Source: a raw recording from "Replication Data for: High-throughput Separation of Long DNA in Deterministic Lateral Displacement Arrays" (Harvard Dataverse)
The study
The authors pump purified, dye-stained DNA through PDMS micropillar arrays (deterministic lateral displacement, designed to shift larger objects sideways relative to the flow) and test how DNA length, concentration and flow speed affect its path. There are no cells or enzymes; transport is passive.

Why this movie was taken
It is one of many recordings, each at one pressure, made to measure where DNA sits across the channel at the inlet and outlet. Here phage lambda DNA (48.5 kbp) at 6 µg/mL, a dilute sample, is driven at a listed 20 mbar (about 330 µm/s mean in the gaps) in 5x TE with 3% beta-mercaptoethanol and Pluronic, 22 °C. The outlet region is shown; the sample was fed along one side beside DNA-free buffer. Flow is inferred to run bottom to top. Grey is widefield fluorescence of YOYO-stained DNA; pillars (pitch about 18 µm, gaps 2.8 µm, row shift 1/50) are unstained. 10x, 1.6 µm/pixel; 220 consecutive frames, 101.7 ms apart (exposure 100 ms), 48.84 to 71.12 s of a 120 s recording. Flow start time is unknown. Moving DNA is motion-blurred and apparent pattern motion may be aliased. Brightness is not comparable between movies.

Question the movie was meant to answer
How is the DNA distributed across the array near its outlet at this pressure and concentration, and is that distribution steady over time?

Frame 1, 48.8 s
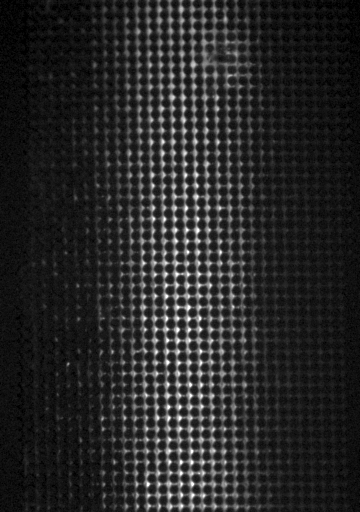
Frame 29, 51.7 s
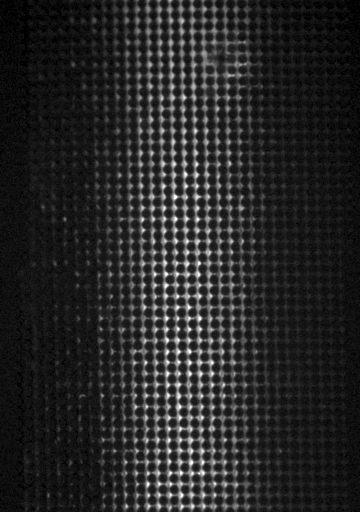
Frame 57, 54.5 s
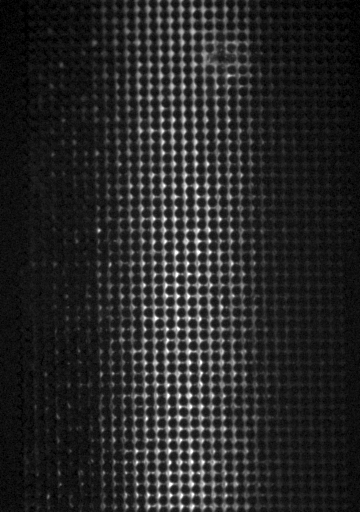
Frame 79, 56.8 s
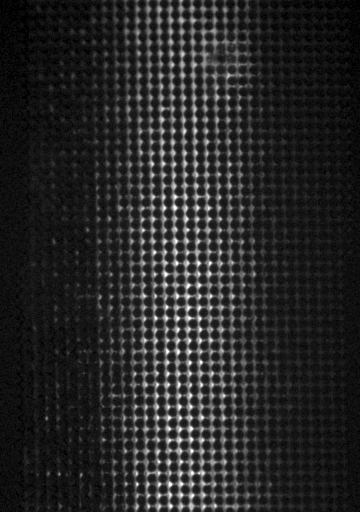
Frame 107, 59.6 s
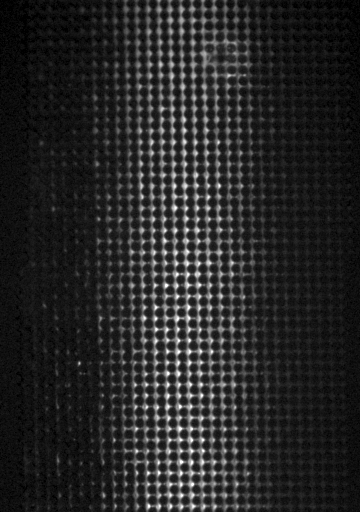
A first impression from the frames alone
The two flanks carry DNA that behaves differently: slow, bright, discrete objects on one side and a faster, dim haze on the other. Seen: compact bright spots occur almost only on the left flank, toward which the lanes lean. The right edge gives way to a smooth, faint lattice of signal. Measured in the notes: left objects mostly move at 55-80 µm/s, while signal from the band's centre rightward commonly moves at 100-120 µm/s and fluctuates independently in each lane. A nominally single-length sample (48.5 kbp) should not sort like this. Inference: the array may be separating clumps, multimers or compact large coils (displaced farther and slowed near pillars, floor or roof) from fragments or stretched chains. A real flow-speed gradient across the array could explain the speed part, although one faint left-flank object reached 105-115 µm/s, so uniformly slow fluid is not enough.

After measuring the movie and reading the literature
Brighter, slower DNA on the displaced side
In one recording of long DNA in a pillar maze, the four sampled lanes farthest toward the displaced side carry bright, mostly slow objects, while the opposite edge carries dim objects of mixed speeds on a steady glow; the brightness difference returns in other recordings and fits shorter DNA being left behind, but the speed difference does not return.

What is missing comes first: there are no tracer beads, no measured DNA lengths, no depth information and no second dilute, low-pressure movie. The causes below are therefore inferred.

The array pushes long DNA to the left in this view. The first reader saw bright, slow spots on that flank and a fast, dim haze on the other.

The brightness difference is seen. Comparing lanes of equal average signal, moving objects are brighter on the left in 10 of 10 pairs. The ratio is small inside the band and several-fold at the edges; the most striking pair is 20-fold raw but 6-fold once the steady floor is removed. Objects as bright as those on the left are nearly absent on the right, although inserted ones were always found there. The right is not only haze: it carries dim moving objects over a steady glow in the fluid. In concentrated DNA the asymmetry returns in 3 of 3 movies, though at 50 mbar only 4 of 7 pairs survive floor subtraction.

The speed difference is also seen, but narrowly. Four left lanes average 65 µm/s (60-72) against 80 in the centre and 85 on the right. Fast signal is nearly missing in 3 of those 4 lanes, and present in all 21 lanes from x92 rightward, including part of the left flank and the bright band. Those other lanes hold slow and fast objects together. One of the slow lanes has only about ten tracks.

Several results go against a strong reading. Brighter objects are not reliably slower within a lane. Dim fast objects could be missed in three left lanes. The left-right speed difference is absent in 2 of 2 testable movies, and at 10 mbar the dense centre is slowest. A focus-based test of depth gave opposite signs on the two flanks.

Length sorting is the simplest account of the brightness. The source paper (PMC9611613, opened) reports that 5 kbp DNA is not displaced, and that an original sample, apparently T4, held many shorter fragments that were lost after re-running the deflected part. A 'single-length' sample with broken pieces should then show a dim undisplaced side. Clumps are not needed: most left objects are about as bright as those in the band.

Why the outermost molecules lack the fast mode is undecided: slow layers near pillars, floor or roof, a slow zone in this run, or chance with few molecules. Theory for rigid particles in slanted arrays (PMC12177873, opened) starts from larger particles moving faster, so slow displaced DNA would be of some interest if repeated with beads and short exposures.

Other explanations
1) Flow-speed gradient in this run (about 20%). Against: slow and fast objects share lanes from x92 to x312; the two low-pressure movies of what looks like the same device (same debris mark) show no left-right gradient. For: only the four outermost usable lanes are slow, so a local slow zone by the side wall would look the same. Beads would be the test; none exist.
2) Height in the channel (about 25%, overlaps the slow-layer idea). The persistent speed fan suits it. I ran a focus proxy: lateral spot width against speed. The signs are opposite (left rho +0.24, slow 1.47 vs fast 1.67 px; right rho -0.30, 2.01 vs 1.74 px), so it gives no consistent support.
3) Few molecules (about 15% for the speed result): x48 has about 8-10 tracks and the window is 22 s.
4) Clumps or multimers (about 10% for most objects): brightness is close to the main band, samples were heated against concatemers, and brightness barely predicts speed. A few objects 2-4 times brighter than their lane median may be multimers.
5) Blur, crowding, display contrast or processing (about 10%): summed flux and matched means limit this; they do explain why the right looked smooth by eye.
6) Glare or free dye: possible for the steady floor (about 40%), not for the dim moving objects.

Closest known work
Nearest: PMC9611613 (opened), the source, same device and sample; reports length-dependent displacement and undisplaced fragments; does not give speed or brightness lane by lane. PMC12177873 (opened, passages): theory for slanted pillar arrays where particle size sets both migration angle and speed; rigid spheres, and its general rule is that larger particles go faster, opposite to the slow displaced DNA here. PMC10893274 (opened, searched passages only): DNA waves in pillar arrays at high concentration; no speed by length in those passages. PMC10603618 and PMC8253478 (openings only, not opened): DNA waves in pillar arrays; capillary hydrodynamic chromatography. Left as new: only the lane-by-lane brightness and speed in dilute lambda DNA, the speed part in one movie. Six searches found no report of it.

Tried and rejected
Single best speed per lane hid the fan. Per-lane modes unstable; replaced by block bootstrap. Within-lane brightness-speed link: weak, mixed sign. Spot width as depth proxy: opposite signs on the two flanks. The raw 20-fold brightness ratio: kept only beside its floor-subtracted value of 6. An apparent slow-left pattern at 20 mbar, 117 µg/mL: not supported by bootstrap. Lane x37: few molecules, many false segments. Absence of dim fast objects in x59-81: not claimed, detector control fails there.
Processing: gamma was inverted, 0.05% of pixels saturated, about 1% zero, mean drift about 2%. The 0.5-px smoothing and fixed contrast apply to both flanks. Low-end clipping and 8-bit steps could distort the weakest right lanes (x312 on). The 100-ms exposure blurs fast objects; fluxes are summed over a full row. Averaging over lanes and frames cannot create the asymmetry, but the 22-s excerpt limits the left lanes to few molecules.

